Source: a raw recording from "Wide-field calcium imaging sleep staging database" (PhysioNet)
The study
A collection of GCaMP recordings from 12 mice at 16.81 Hz, with each 10 s epoch scored by the authors as wake, NREM sleep, REM sleep or artefact. As its name says, the database is for sleep staging from wide-field calcium imaging.

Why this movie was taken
It is one recording of many, not picked for a known event; this minute was chosen to hold a change of scored state if there was one. The authors scored 0-10 s as NREM and 10-60 s as REM. It shows live wide-field GCaMP imaging of the whole dorsal cortex, as processed by the authors, in a single panel; single cells are not resolved. Mid-grey is baseline, white +1.0%, black -1.0%; outside the brain is black. The front appears to be up. There are 504 frames over 0-60 s (about 0.12 s each), each the mean of 2, enlarged 4-fold. Contrast is fixed within this movie but differs between movies. The whole-brain mean appears to have been removed, hiding shared slow waves and making regions look opposed. No stimulus is mentioned; scale and exact genotype are not given.

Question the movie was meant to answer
Does the spatial pattern or timing of cortical calcium signals change during this minute, and does any change line up with the scored states?

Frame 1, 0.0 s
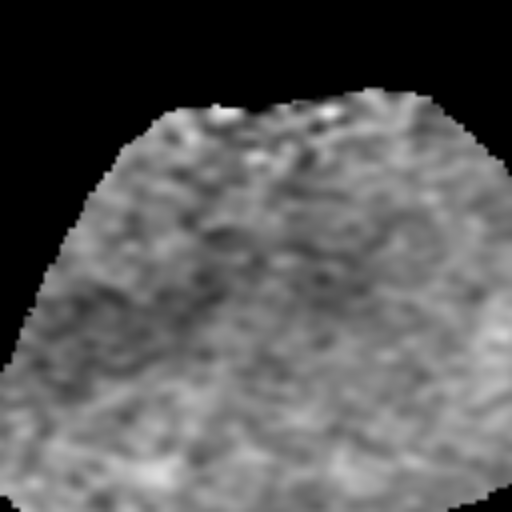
The dorsal cortex of a sleeping mouse is seen here as population activity: when neurons fire, calcium enters through voltage-gated channels and GCaMP brightens, so each point sums many cell bodies and much neuropil, probably mostly of excitatory neurons. Frontal and motor areas lie toward the front, somatosensory cortex laterally, and retrosplenial and visual cortex behind. In NREM sleep, cortical and thalamic circuits are known to alternate between depolarised, firing up states and silent down states, often as travelling slow waves. In REM sleep, cholinergic drive rises and noradrenergic and serotonergic cells fall quiet, which usually weakens those slow waves and lets regions behave more separately. The movie tests whether such a shift accompanies the scored change at 10 s.

The authors score this moment as NREM. Relative to the brain-wide mean, calcium is modestly lower in a band from lateral, probably somatosensory, cortex of one hemisphere toward the midline, and slightly higher in patches of posterior cortex and at the opposite lateral edge. The asymmetry could be a local or travelling down state, but one frame cannot show that. Removing the mean hides any shared slow wave, so weak contrast does not mean a quiet cortex. The fine mottling, and the small strong spots near the front, are probably noise or vessels rather than cell groups.

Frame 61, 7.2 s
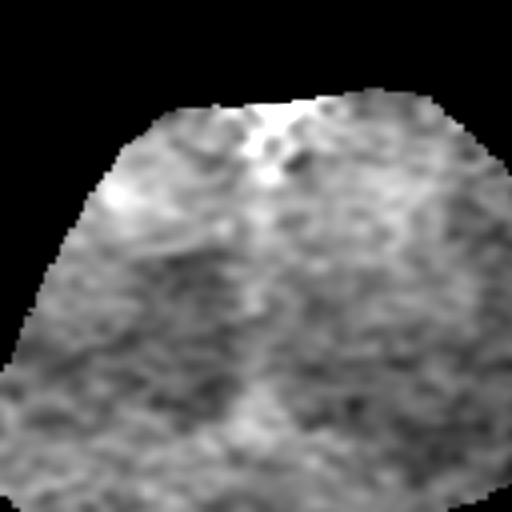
Still in scored NREM, the cortex moves through short-lived regional states, with frontal-motor and more posterior areas often deviating in opposite directions. By about 0.5 s calcium falls on both sides in probable somatosensory cortex, so the one-sided band at 0.0 s was not a lasting asymmetry. Frontal-motor cortex of one hemisphere is then raised from about 0.7 to 2.7 s with only a weak counterpart. Calcium at the posterior edge falls by 1.4 s and stays low until about 5 s, the longest-lived deviation here. At 4.8-5.2 s somatosensory and parietal cortex rise on both sides, and frontal-motor cortex is lowest at 5.4 s. By 7.2 s the pattern has reversed, with raised frontal-motor cortex and low bands over parietal and lateral cortex.

A reversal within 1-2 s fits groups of neurons switching between up and down states, probably out of phase across regions, though mean removal could exaggerate the opposition. The raised midline strip, widening posteriorly, may be cingulate and retrosplenial activity, but the sagittal sinus lies there too, so blood or movement could contribute. The posterior-edge low could also be partly vascular.

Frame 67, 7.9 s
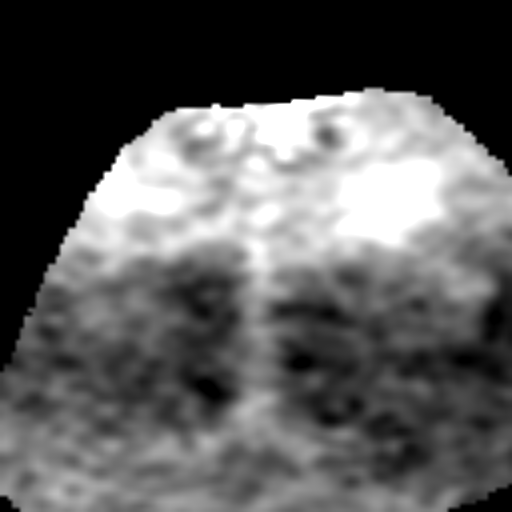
Frontal-motor cortex is building a shared burst of activity in both hemispheres, still within scored NREM. A focus in lateral frontal-motor cortex was already raised on one side at 7.2 s. Its counterpart across the midline then strengthens over about 0.7 s and becomes the larger of the two. Both grow largely in place, while parietal and somatosensory cortex behind them falls relative to the mean, unevenly but most deeply by 7.9 s.

This fits frontal populations entering an up state together, probably recruited by local excitation and coordinated through the corpus callosum and thalamus. The border with the low territory stays nearly fixed, so no wave is seen crossing backward. Because the mean is removed, strong frontal firing alone could make posterior cortex look low, so a posterior down state is not proven.

The raised midline persists through the low zone, leaving medial cortex or the sinus possible. Such strong regional opposition about 2 s before the scored change shows that it is not unique to REM.

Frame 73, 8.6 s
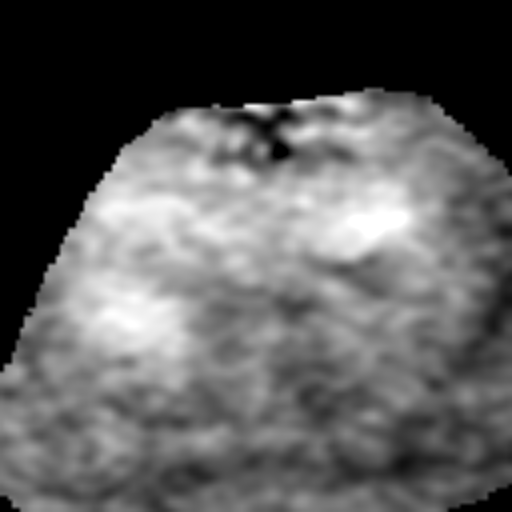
The frontal-motor burst peaks and then collapses, still within scored NREM. The hemisphere with the smaller focus at 7.9 s catches up by 8.0-8.1 s, when raised calcium nearly bridges the midline. It then shrinks, fastest between 8.5 and 8.6 s, leaving one clear focus on the opposite side. An event of about 1 s fits a NREM slow wave: frontal neurons probably drop out of their up state as adaptation currents and synaptic fatigue build, with calcium clearance and GCaMP decay lagging the firing.

From 8.0 s, probable somatosensory cortex behind the catching-up focus also rises, and it outlasts the frontal peak as a separate patch. The border I called nearly fixed therefore gives way on this side, by spread or delayed recruitment, with no equal patch opposite.

Parietal cortex returns toward the mean as the burst fades, as mean removal alone could produce. The midline strip fades with it, so it may mark sinus or tissue that simply did not share its neighbours' drop.

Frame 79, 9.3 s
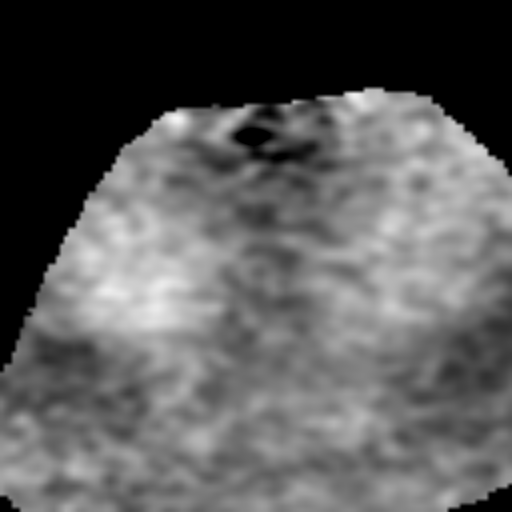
The frontal burst finishes, and relative activity now sits in sensorimotor cortex to either side of a low midline, still in scored NREM. The remaining frontal focus loses much of its contrast by 8.8 s and is only weakly raised by 9.2 s, fitting neurons leaving their up state and the slower decay of calcium and GCaMP. The somatosensory patch in the opposite hemisphere outlasts it with little loss, at about 0.5% throughout, and by 9.3 s is part of a broader raised territory. A fainter counterpart now appears across the midline, so the earlier one-sidedness has softened.

From about 9.0 s medial frontal cortex falls, and posterolateral cortex is low in both hemispheres while the posterior edge rises toward the mean. Bilateral symmetry suggests callosal or shared thalamic coordination, probably with medial frontal cells entering a down state. The midline's reversal from raised to low also fits sinus signal that does not follow its neighbours, but by 9.3 s the drop is wider than a narrow strip. Mean removal may exaggerate it.

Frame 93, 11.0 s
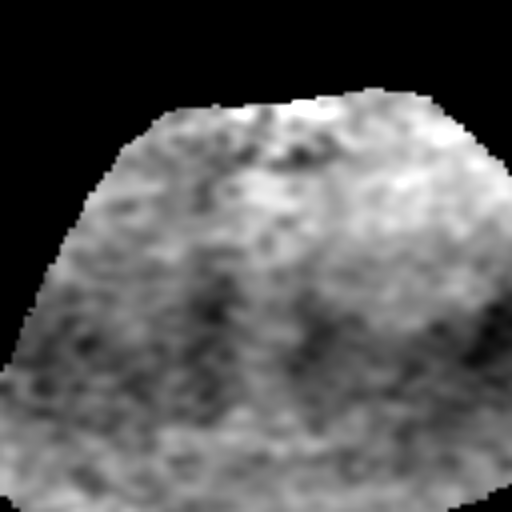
Cortex crosses the scored NREM-REM boundary through a brief lull, then regional opposition returns. The sensorimotor activity fades by about 10.1 s in the hemisphere where it was stronger and lingers weakly opposite until about 10.5 s, probably as its neurons leave their up state. A low patch remains in frontal-motor cortex of the hemisphere that held the stronger sensorimotor patch. From about 10.2 s, medial frontal cortex recovers from its low phase, first on the side away from that patch, and lateral frontal-motor cortex of the same side brightens strongly by 11.0 s, with only a weak counterpart. Parietal and posterolateral cortex fall on both sides over the same period, though mean removal may deepen this.

The midline strip stands out again only as the cortex beside it drops, which supports sinus or medial tissue not sharing that drop.

This front-back pattern, about a second into scored REM, resembles the 7.9 s burst but is weaker and more one-sided. Slow-wave-like alternation may persist through the transition. Scoring in 10 s epochs cannot time the switch exactly, and this single lull, shallow as earlier ones were, does not mark it.

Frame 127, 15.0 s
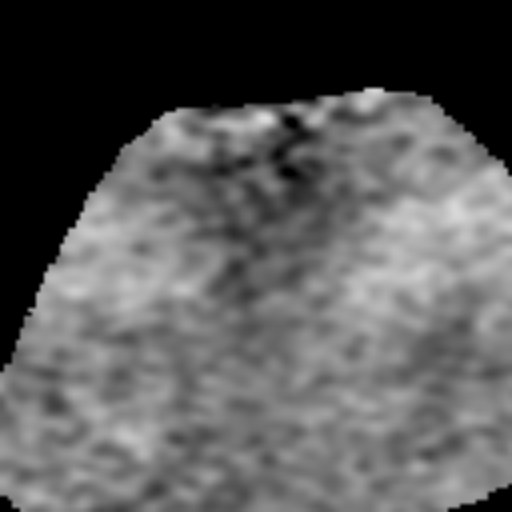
Frontal and sensorimotor cortex keeps producing brief bursts inside scored REM. The one-sided activity of 11.0 s gives way to medial frontal activity by 11.7 s, and by 12.3 s lateral, probably somatosensory, cortex of the previously weaker hemisphere is raised. After a shallow lull at 13.0 s, anterolateral sensorimotor populations become strongly active in both hemispheres by 13.7 s, while posterior cortex falls relative to the mean. One focus has largely faded by 14.3 s and its partner by 15.0 s, leaving mild lateral activity beside low medial frontal cortex.

This bilateral rise, unequal decay and medial low phase resembles 7.9-9.3 s in NREM, so the scored change has not abolished alternation on a scale of about 1 s. Slow-wave-like switching could be lingering; in other mouse work, local slow waves also occur in primary cortices during REM. Twitch-related sensory feedback is another possibility, but movement is not recorded here. Near-mean posterior cortex at 15.0 s need not be quiet, since shared activity is removed.

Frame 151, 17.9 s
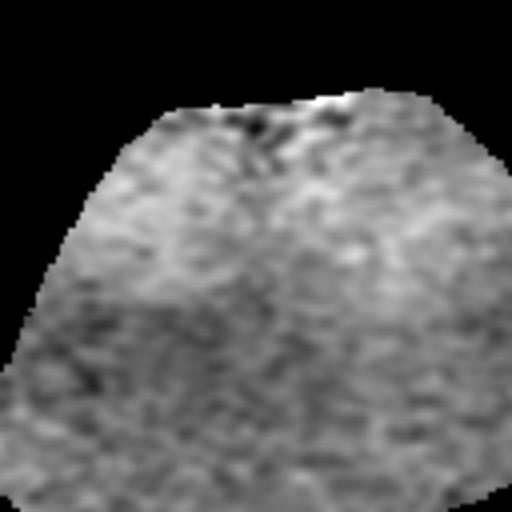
Sensorimotor cortex holds a weak bilateral activity pattern for about 2 s before frontal cortex joins it, still in scored REM. The lateral activity left at 15.0 s does not die out: it stays raised on both sides, with fluctuating strength, while medial frontal cortex remains low, clearest as a midline band at 16.5 s. One side weakens at 16.9 s and returns as a compact patch by 17.4 s, when posterolateral cortex has fallen in both hemispheres. By 17.9 s medial frontal cortex has recovered and raised calcium spans much of the front, while parietal cortex is low, more sharply so in the hemisphere with the compact patch.

Medial frontal neurons are probably leaving a low-firing phase and being recruited alongside lateral populations. The pattern outlasts the roughly 1 s bursts seen earlier, which could reflect steadier REM drive, but one weak episode cannot establish that. Front-back opposition itself persists from NREM, and mean removal may deepen the parietal low.

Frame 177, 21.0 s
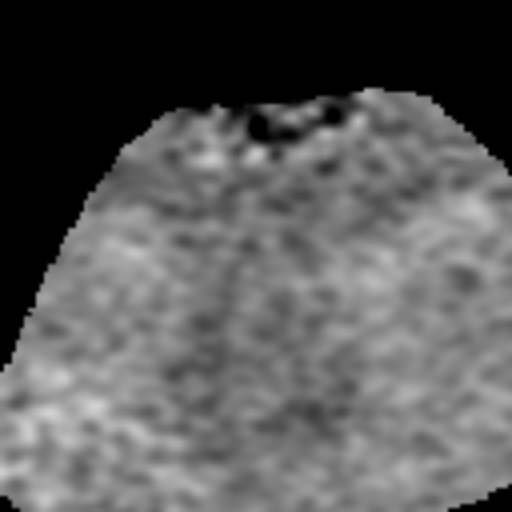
Frontal-sensorimotor cortex fires two bilateral bursts about 1.5 s apart, still in scored REM. The activity building at 17.9 s peaks near 18.4 s, while medial parietal and probable retrosplenial cortex falls. By 19.0 s the more strongly active hemisphere has faded faster than its partner, and by 19.4 s both are near the mean. Both rise again by 19.9 s over much the same territory, with a low band across posterior cortex, and this second burst is largely gone by 20.5 s.

Return to the same sites suggests one recurrent network, probably coupled through callosum and thalamus, recovering from adaptation and re-igniting. This tempo resembles the NREM bursts, so the steadier REM drive I suggested is not supported. By 21.0 s frontal cortex is mildly low, with weak lateral activity on both sides and raised posterolateral cortex in one hemisphere.

At 18.4 s the low zone crosses the midline, which weakens my idea that sinus or medial tissue simply does not share its neighbours' drop.

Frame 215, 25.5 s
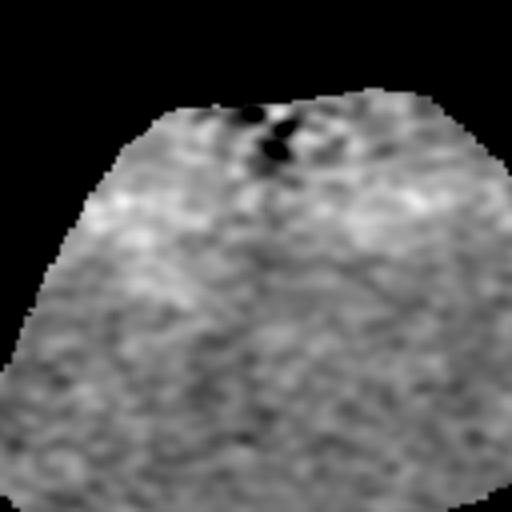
Frontal and sensorimotor cortex passes through a low phase of roughly 2 s before becoming active again, all within scored REM. After a weak bilateral sensorimotor rise near 21.4 s, the hemisphere that had weaker posterolateral activity at 21.0 s drops first in frontal-motor cortex, by 21.7 s. The other follows about a second later, and by 22.5 s its lateral sensorimotor cortex is also low, while posterolateral cortex is relatively raised on both sides, the reverse of the burst pattern. Recovery is unequal too: the first hemisphere to fall is back above the mean by 23.9 s, with medial frontal cortex, and the other lags by roughly half a second. Both are raised by 25.5 s, with the laggard's activity reaching back along sensorimotor cortex.

Staggered entry and exit suggest that each hemisphere's network switches partly on its own, with callosal or thalamic input probably recruiting the slower side. The low phase may be reduced firing, though mean removal could produce it, or the posterior rise, from opposite changes elsewhere. No strong burst occurs between about 20.5 and 24 s, a longer gap than before, but one gap does not establish a REM-specific slowing.

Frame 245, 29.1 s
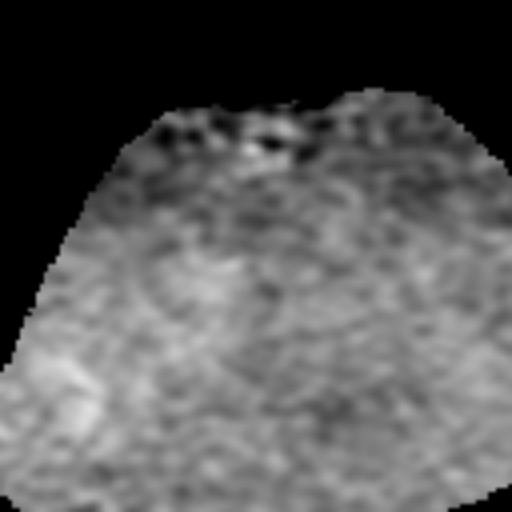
Sensorimotor cortex fires again after a brief lull, then the front-back pattern flips within about 0.6 s, still in scored REM. The hemisphere that lagged at 25.5 s keeps its lateral activity longer, to 26.1 s, while its posterolateral cortex is low. By 26.7 s the raised focus is in medial frontal cortex of the other hemisphere, and at 27.3 s contrast is weak. Sensorimotor cortex then rises on both sides by 27.9 s above a low posterior band, and the former laggard becomes the stronger side at 28.5 s.

Medial frontal cortex dips first, from about 28.6 s. Between 28.8 and 29.0 s lateral frontal-motor cortex then drops while posterolateral cortex jumps from low to raised, more strongly in that stronger hemisphere, and a more medial sensorimotor area stays raised. Frontal neurons are probably dropping into a down state as posterior populations fire. The two swings are almost simultaneous, with no raised front seen crossing the cortex between them, so joint switching, perhaps through thalamus or long-range cortical links, fits better than backward spread. The posterior patch is too local for mean removal alone to explain. Fast alternation continues well into REM.

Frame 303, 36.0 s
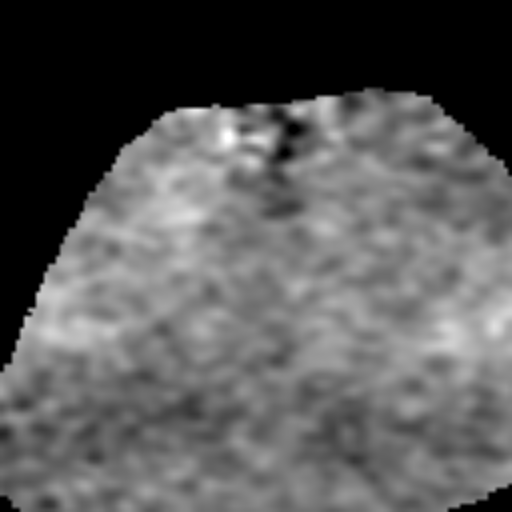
Activity shifts from frontal-motor to posterior cortex for several seconds, well inside scored REM. The posterolateral patch of 29.1 s fades by 29.6 s, while frontal-motor cortex of the same hemisphere briefly rises to 30.0 s. Posterolateral activity then starts afresh from 30.1-30.2 s, and by 31.2 s large populations on both sides are strongly active, probably in lateral visual or neighbouring sensory cortex. One side fades by 32.0 s, while the other holds weaker activity until about 34 s. Relative activity then appears medially by 33.6 s and flanks the midline at 34.8 s, probably in parietal or retrosplenial cortex. Frontal-motor cortex is mostly low until about 35 s, lowest near 34.0 s.

Such local, paired foci cannot come from mean removal alone. High visual and retrosplenial activity with suppressed motor cortex is the typical REM pattern in other mice, where occipital activity also peaks about 0.9 s after pontine waves (PMC9653484). A pontine drive is therefore plausible here, though unrecorded.

By 36.0 s frontal-motor cortex is raised on the side with the first patch, lateral cortex is raised bilaterally, and posterior cortex is low. This posterior-led phase starts about 20 s after the scored switch, so it does not mark REM onset.

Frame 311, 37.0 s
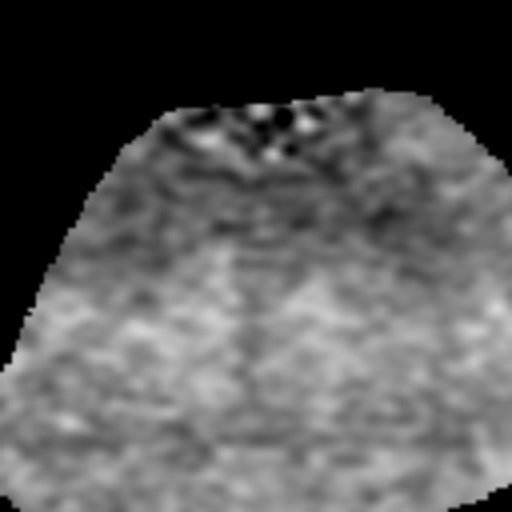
Frontal-motor cortex drops into a low phase that starts near the midline and widens to both sides over about 0.5 s, inside scored REM. The one-sided frontal activity of 36.0 s lasts to 36.1 s but is largely gone by 36.4 s, when medial frontal cortex is already dimming. The low zone deepens at 36.6 s and spans lateral frontal-motor cortex of both hemispheres by 36.9-37.0 s. This order fits a down state spreading outward from medial frontal circuits, although staggered silencing of separate populations would look similar.

Posterior cortex loses its low phase over the same interval, and parietal and medial sensorimotor populations rise on both sides of the midline, most clearly from 36.6 s, joining the lateral activity already present. Mean removal may inflate this rise. The front-back flip again takes under a second.

A narrow midline strip stays lower than the raised parietal cortex beside it, which again favours sinus signal that does not follow its neighbours.

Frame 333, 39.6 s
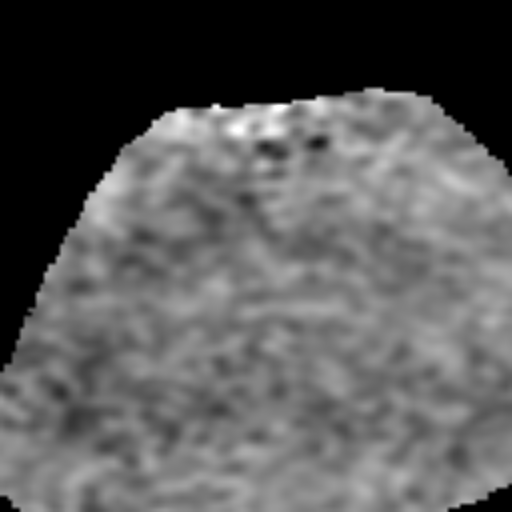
Frontal-motor cortex goes through two closely spaced low phases before the regional opposition subsides, still in scored REM. At 37.5 s medial frontal cortex is already back near the mean while lateral frontal-motor cortex stays low on both sides, which fits the outward-moving silence suggested at 37.0 s. By 37.8 s the low phase has returned, deeper and including medial cortex. This time the lateral populations recover first, by 38.3 s, leaving a mainly medial low zone that fades through 38.8-39.1 s. The reversed order argues against a fixed medial-to-lateral sequence; the circuits probably re-enter a down state before recovering fully.

Parietal and somatosensory cortex is strongly raised at 37.5 s, and by 37.8 s the activity extends to the posterior edge, which had been low. Backward spread or delayed recruitment could explain this; mean removal alone would not shift the peak backward.

By 39.6 s anterolateral activity is weakly returning and posterolateral cortex is low in one hemisphere, perhaps the start of another reversal.

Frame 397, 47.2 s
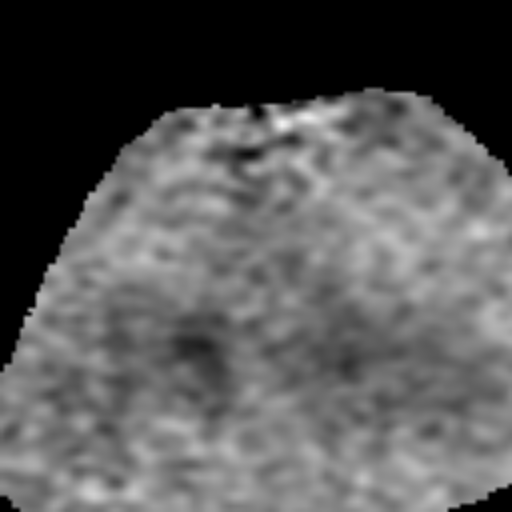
Parietal cortex enters a prolonged low phase at about 42.4 s, still present at 47.2 s, while sensorimotor cortex is only weakly active, still in scored REM. The reversal I anticipated at 39.6 s does not follow directly: lateral frontal and sensorimotor populations are low on both sides at 40.2-40.7 s and back near the mean by 41.0 s. At 41.9-42.1 s low signal again lies laterally, in frontal and posterolateral cortex, more so in the hemisphere whose posterolateral cortex was already low, and medial posterior cortex is slightly raised. By 43.4 s anterolateral cortex has recovered bilaterally. The parietal low is deepest between 42.9 and 44.0 s in that same hemisphere and remains deep there until 46.4 s, with compact patches on either side of a midline nearer the mean.

Mean removal alone cannot carve out such paired patches, so parietal neurons are probably firing less, coordinated by callosal or thalamic input. The low lifts partly near 44.8 s and more clearly near 46.7 s, which suggests repeated down states rather than one steady silence, though residual blood-volume signal could contribute. No strong frontal burst occurs, but this comes over 30 s after the scored switch.

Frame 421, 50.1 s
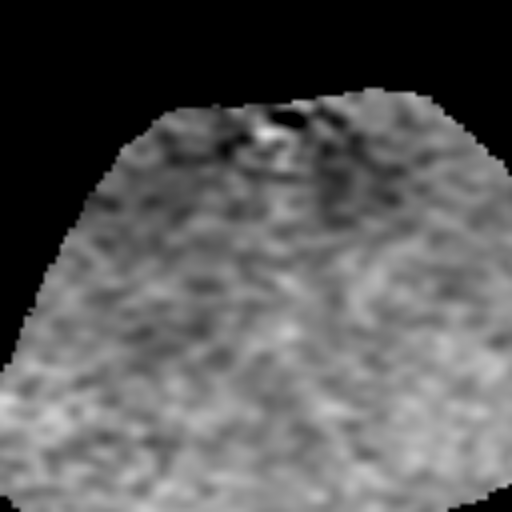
Parietal and frontal cortex exchange low phases over about 3 s, still in scored REM. The paired parietal lows persist at 47.6 s, about equal on the two sides or slightly deeper in the other hemisphere, while a sensorimotor focus rises in the hemisphere that had been deeper. By 47.9 s the parietal lows have largely lifted, posterolateral cortex of that hemisphere is briefly raised, and medial frontal cortex dips at about 48.0 s. The lows are already returning by 48.2 s and are deep at 48.3-48.6 s, alongside frontal-sensorimotor activity on both sides, and they reach posterolateral cortex behind the stronger focus. This interruption of only a few tenths of a second supports the repeated brief down states I raised at 47.2 s over one sustained silence, and makes slow blood-volume signal a weaker explanation.

The burst weakens by 49.1 s and contrast is low at 49.6 s. By 50.1 s frontal-motor cortex is low bilaterally, with posterolateral cortex relatively raised. Frontal neurons are probably entering a down state after the burst, as at 29.1 s, though mean removal may create some of the diffuse posterior rise. Fast front-back alternation thus continues 40 s after the scored switch.

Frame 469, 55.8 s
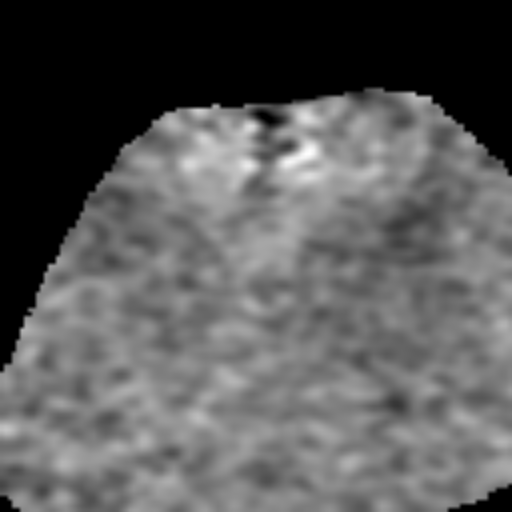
Posterior cortex leads for about 4-5 s before activity returns to medial frontal cortex, still in scored REM. The diffuse posterior rise of 50.1 s resolves into paired regions by about 51.2 s and compact foci on both sides of the midline from 51.9 s. These are strongest at 52.6-52.9 s (about 0.5-0.6%), probably in medial visual or retrosplenial cortex. Such foci make mean removal a weaker explanation than I suggested at 50.1 s. These populations are probably firing together through callosal or thalamic coupling, and strong retrosplenial and visual activity with quiet motor cortex is characteristic of REM in other mice (PMC9653484).

Frontal-sensorimotor cortex stays mostly low until about 53.0 s. At 53.8 s its anterior edge has recovered, while the low territory extends back across parietal and lateral cortex. By 54.4-55.2 s paired lows again sit in lateral frontal cortex, so the low phase shifts to and fro rather than travelling steadily backward.

The posterior foci weaken slowly from 53.3 s and fade between 55.2 and 55.8 s. By 55.8 s medial frontal populations are raised in both hemispheres, between low lateral sensorimotor areas, probably a new up state.

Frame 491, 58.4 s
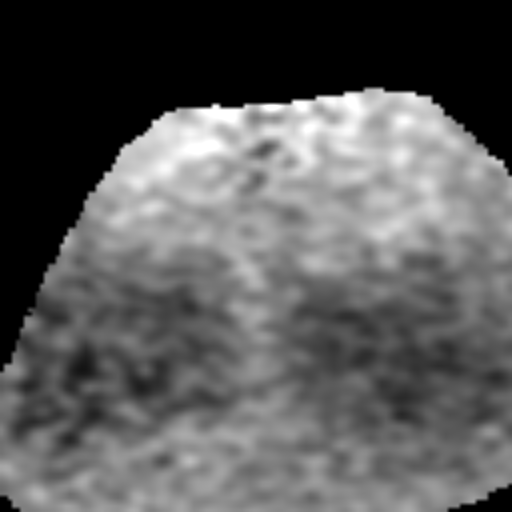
Frontal-motor cortex becomes active in two bilateral steps after a weak phase of about 2 s, still in scored REM. The medial frontal activity of 55.8 s stays modest, and lateral sensorimotor cortex, low on both sides until 56.5 s, returns toward the mean. Raised calcium widens across frontal cortex from 57.4 to 57.7 s, dips at 57.9 s, then spreads again, and by 58.2-58.4 s it spans lateral frontal-motor and sensorimotor populations of both hemispheres, probably recruited by local excitation and callosal or thalamic input.

Posterolateral cortex dips briefly near 57.0 s, more in one hemisphere, and has nearly recovered by 57.3 s. The sustained low begins with the first frontal step, is present on both sides by 57.6 s, and extends toward the midline by 58.4 s. The brief dip may be a local fall in firing, but the sustained low does not lead the burst, so mean removal or shared switching could produce much of it. The midline and posterior edge stay near the mean.

This pattern matches the NREM burst at 7.9 s in layout, with about half its regional contrast. Front-back opposition alone therefore does not separate the scored states here, although its strength may.

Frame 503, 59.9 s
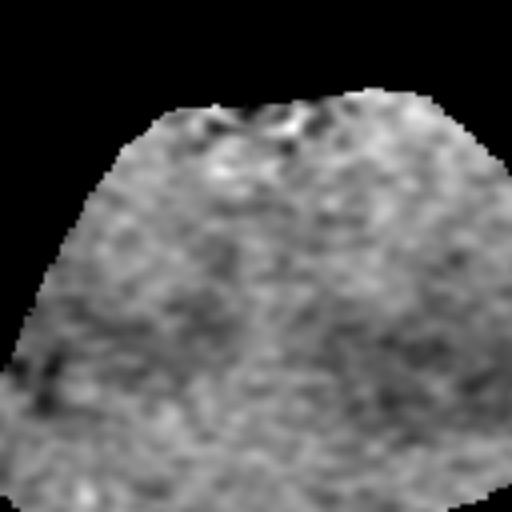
Frontal-motor neurons leave their burst within about a second, still in scored REM, as adaptation and synaptic fatigue probably end the up state. By 58.7 s strong activity has retreated toward the front edge. By 58.9-59.2 s weaker activity extends back through sensorimotor cortex, more clearly in one hemisphere, which fits delayed recruitment or backward spread, as after the NREM burst. The posterior lows meanwhile lift first near the midline and shrink to posterolateral cortex. By 59.9 s a shallow low again reaches parietal cortex while frontal cortex is only weakly raised, a change too small to tell renewed silence from mean removal. The flickering spots at the front midline are probably vessel or noise.

Over the minute, front-back opposition recurs in both scored states, but its strength falls: regional contrast averages about 0.25% until 15 s and about 0.16% after 20 s. Patterns reversed within about 2 s in NREM and again at 20-30 s, whereas those after 30 s tended to outlast 2 s. The strongest and longest posterior-led phases came well into REM. None of these changes falls at 10 s, and only 10 s of NREM is available for comparison.

